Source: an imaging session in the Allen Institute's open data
# Layer 1 inhibitory cells step back when the task begins

A mouse is running in front of a grey screen, and the inhibitory neurons at the very top of its visual cortex are busy. Then pictures begin to flash, and the mouse starts working for water. Within seconds two thirds of those cells turn down, while a set of deeper inhibitory cells turns up. The arrangement holds for an hour and largely reverses when the pictures stop.

A similar division appears inside every flash cycle. Most superficial cells climb during the blank before a picture and fall once it arrives, while deeper cells more often answer the picture itself. One event overrides the division: when the mouse stops to drink, more than nine in ten inhibitory cells dim together. All of this comes from one session in one mouse. Mechanisms are proposals, because nothing was perturbed and no cell's subtype was identified.

## The circuit and the experiment

Other work has shown that cortical inhibitory neurons divide their labour. Parvalbumin (PV) cells inhibit the cell bodies of excitatory neurons. Somatostatin (SST) cells inhibit their dendrites. VIP cells mainly inhibit SST cells. Layer 1, just under the brain surface, has its own inhibitory cells, many marked by the gene NDNF. They sit among the dendritic tips that receive feedback from other brain areas. In auditory cortex, NDNF cells give those dendrites long-lasting inhibition and are themselves held in check by SST cells (Abs et al., 2018, Neuron).

Here the calcium indicator jGCaMP8s was expressed across inhibitory classes in a four-month-old male mouse. Eight planes of primary visual cortex, each 400 µm wide, were imaged about 11 times a second at depths from 42 to 300 µm. The top two planes should lie in layer 1 and at its lower border, and the rest mostly in layer 2/3. The account covers 442 cells, leaving out those seen twice in neighbouring planes and those at the edge of the field. Activity is given as ΔF/F, the percentage by which fluorescence exceeds a cell's baseline, and differences in it as points.

The mouse was at a late stage of training in change detection. One of eight natural images flashed for 0.25 s every 0.75 s, with grey gaps between, and a lick just after the image changed earned water. No flashes were omitted. Five minutes of grey screen came before and after the hour-long task, and a 30-second film then played ten times.

The mouse caught 126 of 143 changes, licking after a median of 0.45 s. It was impulsive, also licking at 20% of the repeated flashes on which it should have waited. And it was a tireless runner, moving for 83% of the task and averaging 30 cm/s. Running is therefore this circuit's ordinary condition, and stopping is the event.

## 1. The task exchanges one set of inhibitory cells for another

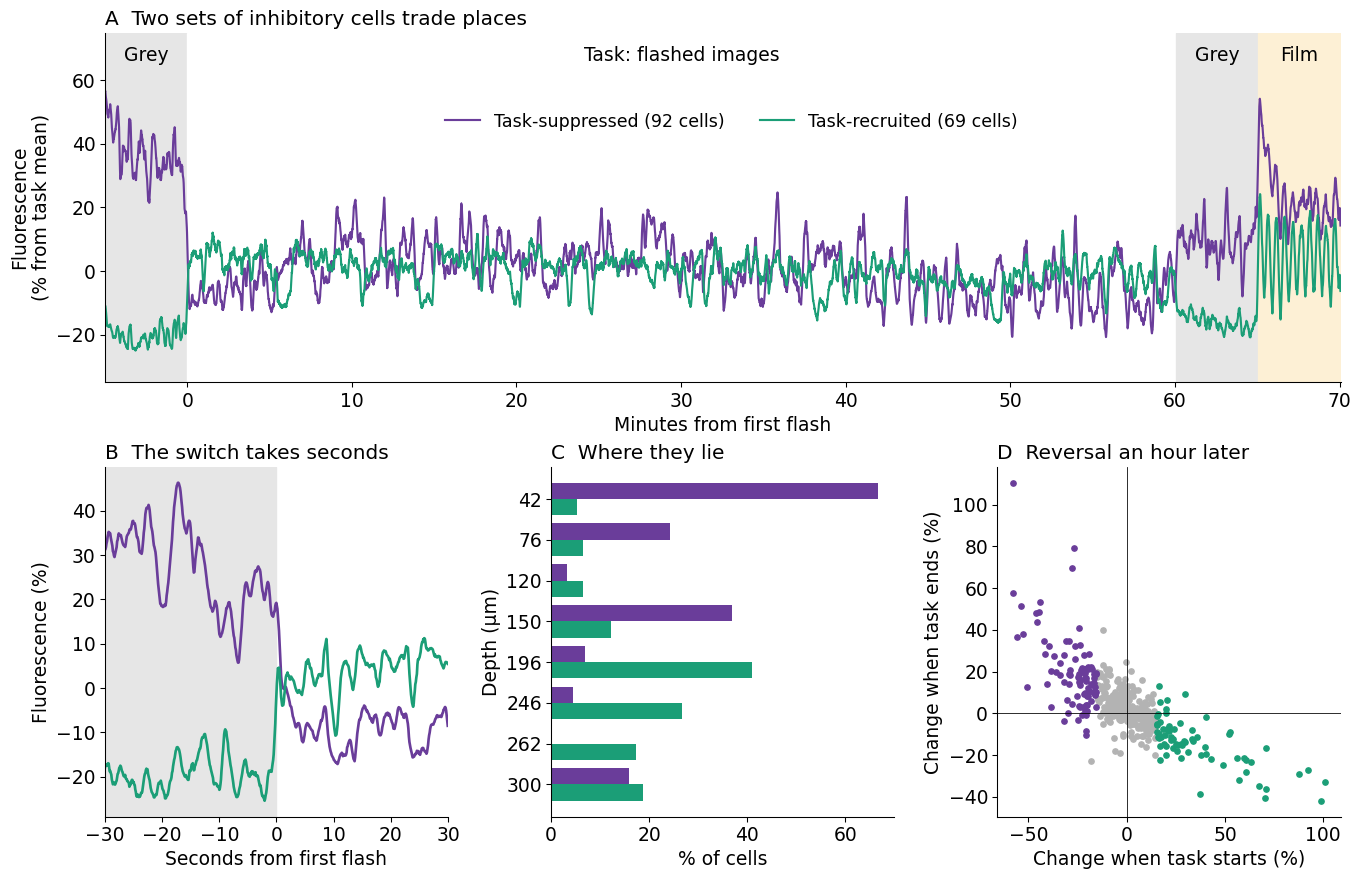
When the flashes began, 92 cells lost at least 15% of their fluorescence and 69 gained at least as much, comparing periods of running on both sides. The task-suppressed cells fell by a median of 24%. They included 38 of the 57 cells at 42 µm, and 76 of the 92 lay at 150 µm or above. Of the task-recruited cells, 51 lay at 196 µm or below, although the deepest plane had some of both kinds. The 120 µm plane only appears to be spared, because background signal shrinks percentage changes in dim cells. Judged against their own fluctuations, 28% of its cells were suppressed.

The recruited cells rose with the very first flash. The suppressed cells had sagged as the mouse paused in the last seconds of grey, and they lost a further fifth of their fluorescence by the fourth flash. An hour later, when the flashes stopped, 93% of each set moved back the other way, although the suppressed cells did not regain their opening level. Across all cells, the change at the start predicted the opposite change at the end (rank correlation −0.75).

Bleaching or slow drift would not reverse on cue. Speed does not explain the switch either, since the fall was still 24% when only running at 25–45 cm/s was compared. The neuropil, the mesh of fibres around each suppressed cell, lost only about 3% as much light as the cell did.

One possible mechanism is that the images drive deeper interneurons, perhaps SST cells, whose ascending axons inhibit NDNF and VIP cells. If so, the task changes which cells control the dendrites of excitatory neurons. Whether it takes engagement, or only flashing pictures, is unknown, because the mouse did not watch them passively in this session.

## 2. A film raises both sets of cells

The superficial cells are not simply switched off by anything visual. During the film, 92% of the task-suppressed cells were brighter than in the last quarter-hour of the task, again comparing running with running. Most of that rebound had already happened on the grey screen in between. Against that grey screen, the film added a median of 7% in task-suppressed cells and 22% in task-recruited ones. Among all cells at 42 µm it added 18%, and at 246–300 µm almost nothing. The suppressed cells also followed the film's content, with a median correlation of 0.79 between their responses on alternate showings.

Their response was strong at first and wore off quickly. They averaged 81% ΔF/F on the first showing, 64% on the second and 52% on the third, then held near 50%. That compares with 40% during running on the preceding grey screen and 18% during the task. Over those three showings the mouse sped up from 33 to 55 cm/s, so slowing down cannot explain the decline. The task-recruited cells faded less, from 37% to 30%.

VIP cells are known to be driven by novel images and suppressed by familiar ones in this task (Garrett et al., 2020, eLife). A reasonable guess is that the superficial cells here favour input that is fresh or arousing, though ordinary adaptation could also make them fade. The film also differs from the flashes in having motion, no gaps and no rewards, and the mouse may have seen it on earlier days.

## 3. Superficial cells climb before each flash, chiefly while the mouse runs

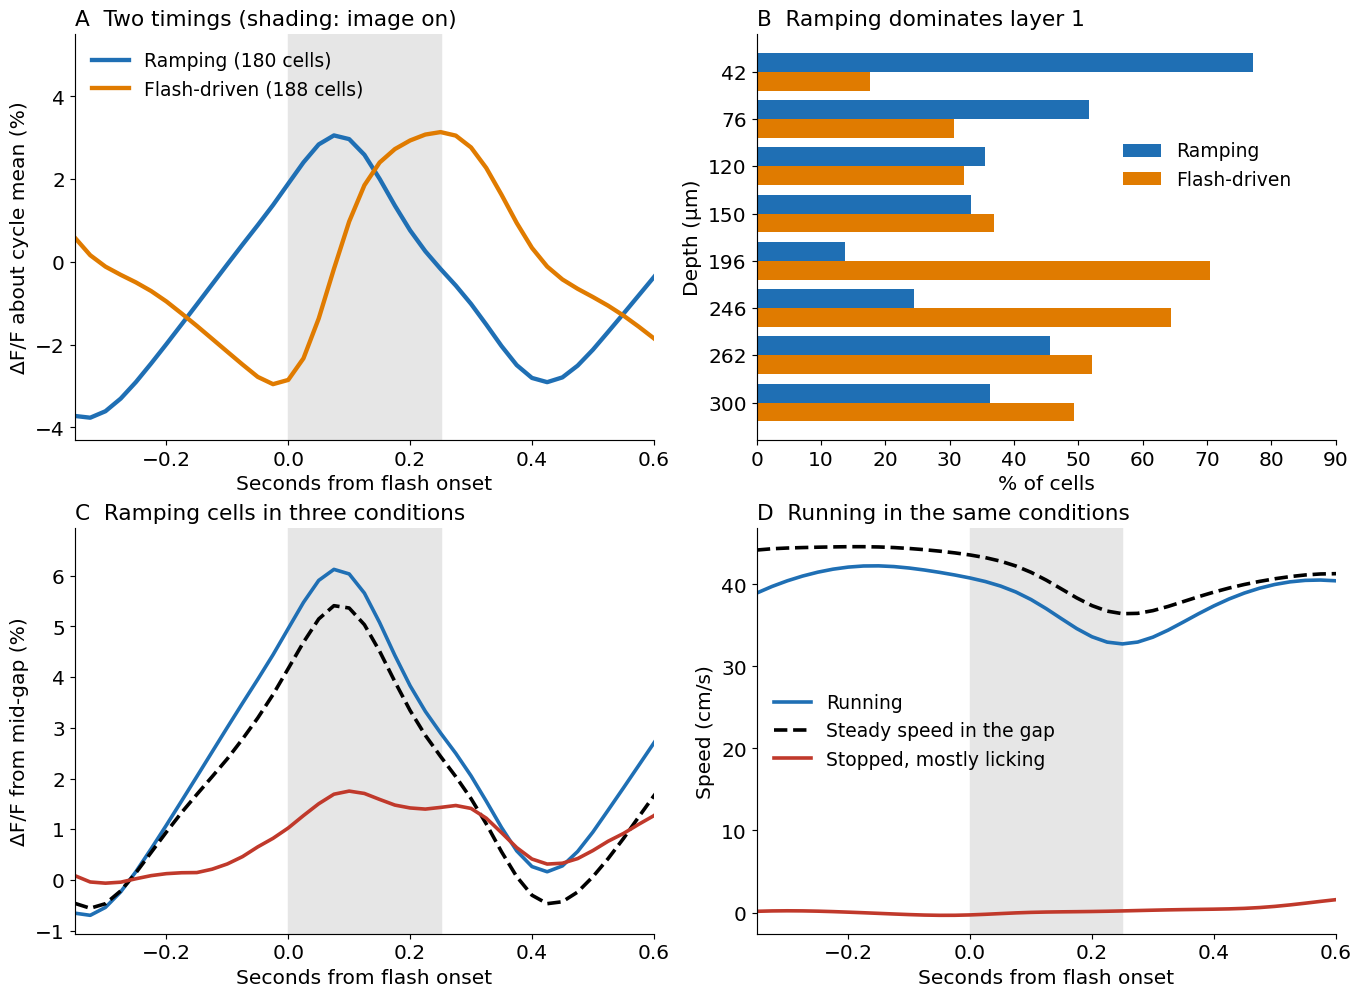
During the grey gap, 180 cells (41%) grew steadily brighter. These ramping cells gained 3.8 points over 0.2 s late in the gap. They peaked about 0.1 s after the image appeared, then fell until about 0.43 s. Another 188 cells (43%) had no ramp and were driven by the flash, rising 5.9 points and peaking near its end. The two kinds are ends of a continuum, and 33 ramping cells also stayed raised through the flash.

Ramping cells made up 77% of the population at 42 µm, 52% at 76 µm and only 14% at 196 µm, where 70% were flash-driven. They became commoner again in the two deepest planes, at 36–46%. This timing largely matched the switch at task onset: 67 of the 92 task-suppressed cells ramped, and 57 of the 69 task-recruited cells were flash-driven.

The mouse had a rhythm of its own. Even when it did not lick, it braked by about 8 cm/s at each flash and sped up in the gap. The ramp could have been a copy of that acceleration, but it mostly was not. It measured 3.0 points when speed was steady through the gap and 2.4 when the mouse was slowing.

The ramp did depend on the animal's state. On 82 repeated flashes when the mouse stood still, it shrank to 0.6 points, while flash-driven cells kept about four fifths of their response. The mouse was licking during 95% of those flashes, so stillness and licking are hard to separate.

Ramping between familiar images is established for VIP cells, in which it persisted in stationary mice (Garrett et al., 2020). Its prevalence at 42 µm suggests that layer 1 types share it. It need not be a prediction. A cell that is steadily excited during running and knocked down by each flash would recover in just this way. Nor did the ramp announce the mouse's decision: it was 3.7 points before mistaken licks and 3.8 before correct waiting.

## 4. An image change evokes a burst, whatever the mouse decides

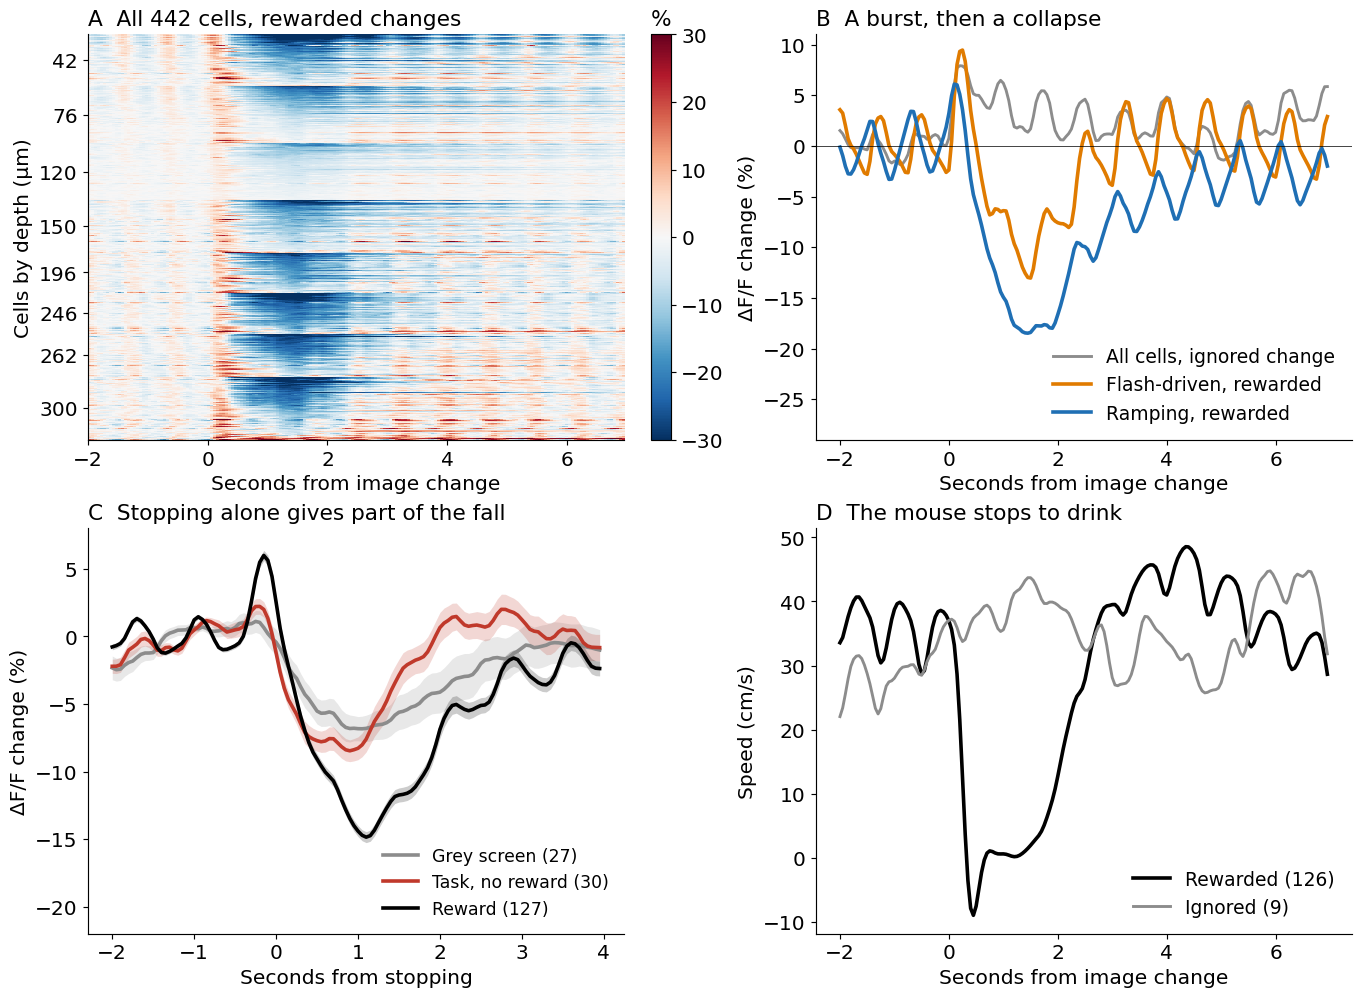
In its first quarter second, a changed image raised the population by 6.7 points, against 2.7 for a repeated one. The response was reliably larger in 204 cells and smaller in only two.

This burst followed the screen. On the nine changes that the mouse ignored entirely, it was within a point of its size on those it caught. When the mouse licked at an unchanged image, the response was just 2.0 points. The population average thus showed no false change signal before false alarms, and no loss of the true signal on those few lapses. The probable source is excitatory input that has adapted to the repeated image and is fresh for the new one. The mouse's errors may arise elsewhere, but nine lapses, five of them in the task's last five minutes, are thin evidence.

## 5. Inhibitory activity collapses while the mouse drinks

After the burst, the mouse stopped for a little under two seconds to collect its water. Between 1 and 1.75 s after the change, 407 of the 442 cells (92%) were reliably below their previous level, and only five were above it. The population lost 13 points, about a tenth of its measured fluorescence. That took it almost to baseline, which marks the cells' quietest moments and need not mean silence. It fell on virtually every one of the 126 rewarded changes. On ignored changes the mouse kept running and activity rose by 3 points.

Stopping accounts for much of this. Half a second to a second into a rewarded stop, the population was down 11.6 points. It was down 8.1 in unrewarded stops during the task, and 6.2 in stops in front of the grey screen, where the fall was as large without licking. The same cells fell most in rewarded and unrewarded stops (correlation 0.86). The extra fall with reward could reflect sustained licking, the new image or the water itself.

A shift of focus should brighten some cells and dim others, which fits poorly with so one-sided a result. The neuropil dimmed too, but 361 cells still fell when its signal was subtracted in full.

Running is known to raise the activity of VIP, SST and PV cells alike during visual stimulation (Pakan et al., 2016, eLife). The collapse is probably the sudden withdrawal of that drive. The surprise is how few cells went the other way, since reward activates most VIP cells across the cortex during initial learning (Szadai et al., 2022, eLife). In this practised mouse, any such signal was absent, brief or buried under the effect of stopping.

The two kinds of cell recovered differently. Just after three seconds the mouse was running faster than before the change and flash-driven cells were back to normal. Ramping cells were still 6.4 points down, and 2.9 down after six seconds. Task-suppressed cells then seemed to keep creeping upward, by 1.9 ± 0.5 points for each doubling of the wait since reward, allowing for running and licking. That last effect is tentative. A plain early-versus-late comparison in the 38 longest waits was marginal (p = 0.06), and time since reward is nearly the same thing as time since the image changed.

## 6. Each image holds the population at a stable pattern of levels

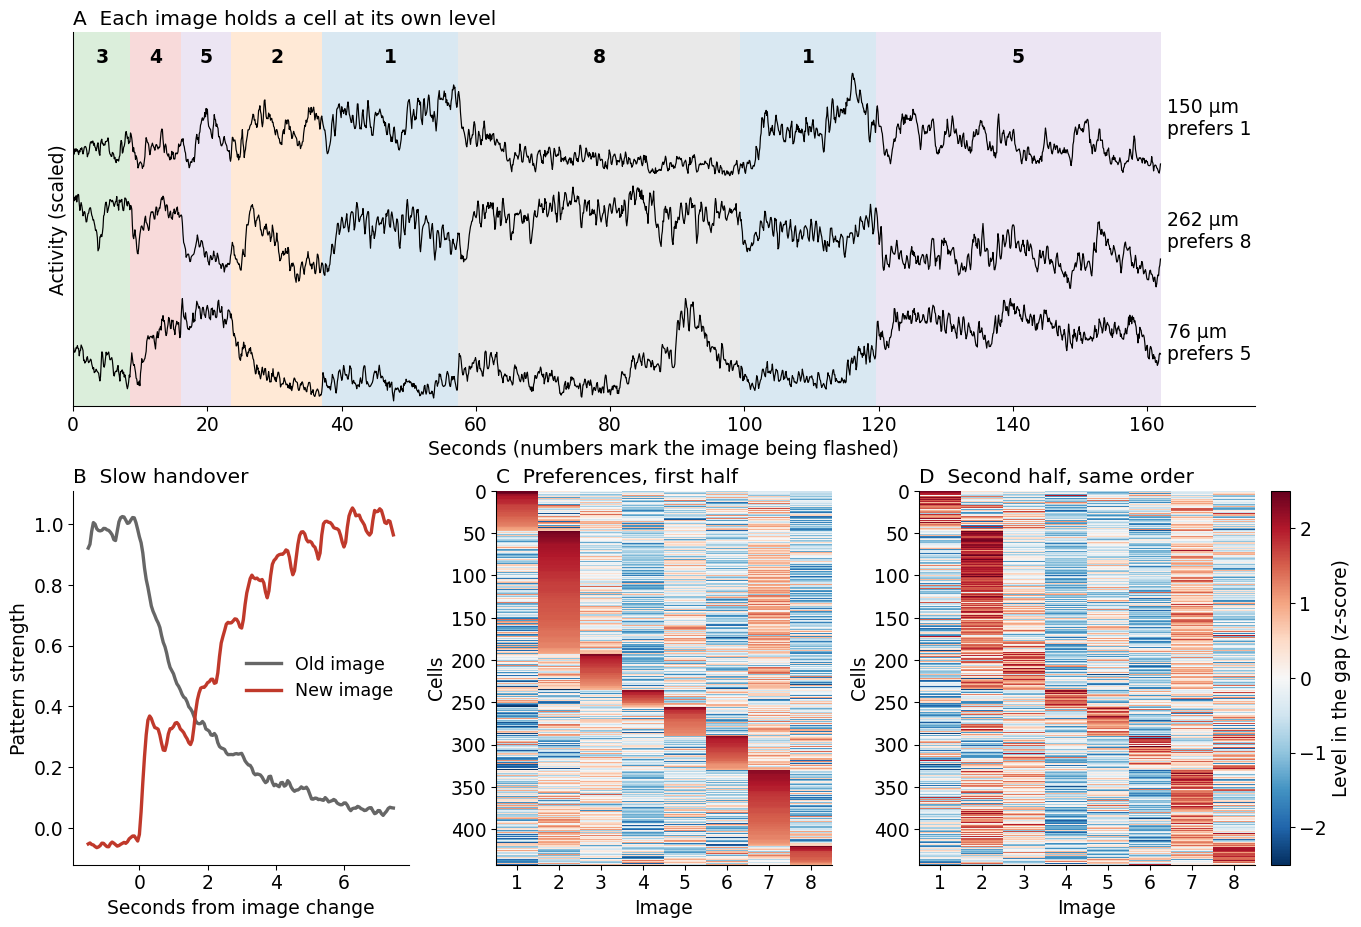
The flash-by-flash ripple rides on something larger. For as long as one image kept repeating, each cell held a level characteristic of that image, even in the gaps. In the last 0.2 s of grey, 416 cells (94%) differed reliably among images. The median difference between a cell's best and worst image was 16 points, more than twice its 7-point ripple.

Activity in a single gap identified the current image more than 99% of the time, on stretches of the task held out for testing. Shuffled labels gave 13%, and running speed alone gave 15%. Even the 57 cells at 42 µm gave 86%, so suppression leaves layer 1 well informed about the picture. Preferences were unevenly shared, with 35% of cells favouring one image and 18% a second. The mouse ran slightly faster during those two, but allowing for speed left the preferences almost unchanged.

Preferences also lasted. A cell's profile across the eight images correlated at a median of 0.86 between the two halves of the task, close to the 0.89 between interleaved samples. The favourite image stayed the same in 62% of cells, against 66% for interleaved samples and 20% by chance. The patterns of the first 20 minutes identified the images of the last 20 with 95% accuracy.

It is tempting to call this a memory of the image, but slow calcium could produce much of it. After a change, the old pattern faded smoothly to half strength in about a second. A signal that slow would bridge a half-second gap with no further spikes. The new pattern overtook the old at about 1.7 s, but the pause to drink seems to have held it back, since on the nine ignored changes it needed only 0.9 s. The cells themselves registered the new picture at once. Their rise during its first flash identified it 89% of the time, before the mouse's typical lick.

Flash-driven cells behaved much as slow calcium predicts. Their best-to-worst difference shrank by 9% over 0.2 s of the gap, near the 12% expected from the old pattern's rate of fading. In ramping cells it barely shrank. They may receive image-specific input during the blank, though only electrical recording could settle that.

## 7. Cells fluctuate in groups, on top of a common drive

Beyond what images, running, licking and slow drift explained, cells still rose and fell together from flash to flash. Pairs in different planes correlated at 0.13 on average, or 0.09 with the neuropil fully subtracted. One shared fluctuation carried 17% of this leftover variance, against under 1% by chance, and 95% of cells followed it in the same direction. Arousal is the obvious candidate, but no pupil measurement was available to test it.

Smaller groups, identified in the first half of the task, held together in the second. One comprised 44 cells, mostly in the top two planes and 89% of them ramping. They correlated at 0.37 with each other and 0.18 with the rest. Another comprised 33 cells, mostly at 196–246 µm and 88% of them flash-driven, with correlations of 0.36 and 0.18. Both stayed coherent in front of the grey screen. A third group of 25 cells, nearly all flash-driven and scattered through every depth, stood apart. Its members correlated at 0.16 with each other and −0.01 with everyone else. Such groups may be subtypes that share inputs or electrical coupling, although their boundaries were not sharp.

These fluctuations also count against the simplest reading of the opening result. If task-recruited cells alone set the level of task-suppressed cells, the two sets should move in opposition. Instead, pairs correlated weakly but positively (0.08), and only slightly negatively (−0.03) once the shared fluctuation was removed. The film's onset raised both sets. And one image drove the recruited cells far less than the other seven did, to 6% ΔF/F against 22%, yet the suppressed cells stayed just as low, at 21% against 20%. Any inhibition between the two sets probably works beneath shared excitation, or comes from only some of the recruited cells.

## What the session suggests

Three influences appear to set inhibitory activity in this patch of cortex. A drive tied to running lifts nearly every cell and drops away at each drink. The stream of flashes shifts the balance from layer 1 toward deeper cells, both within each cycle and across the hour. The particular image then sets each cell's own level, reproducibly from start to finish.

The guess that most deserves a test is that SST cells cause the shift. It predicts that many task-recruited cells will prove to carry SST markers, and that silencing them will keep layer 1 active when the pictures begin.

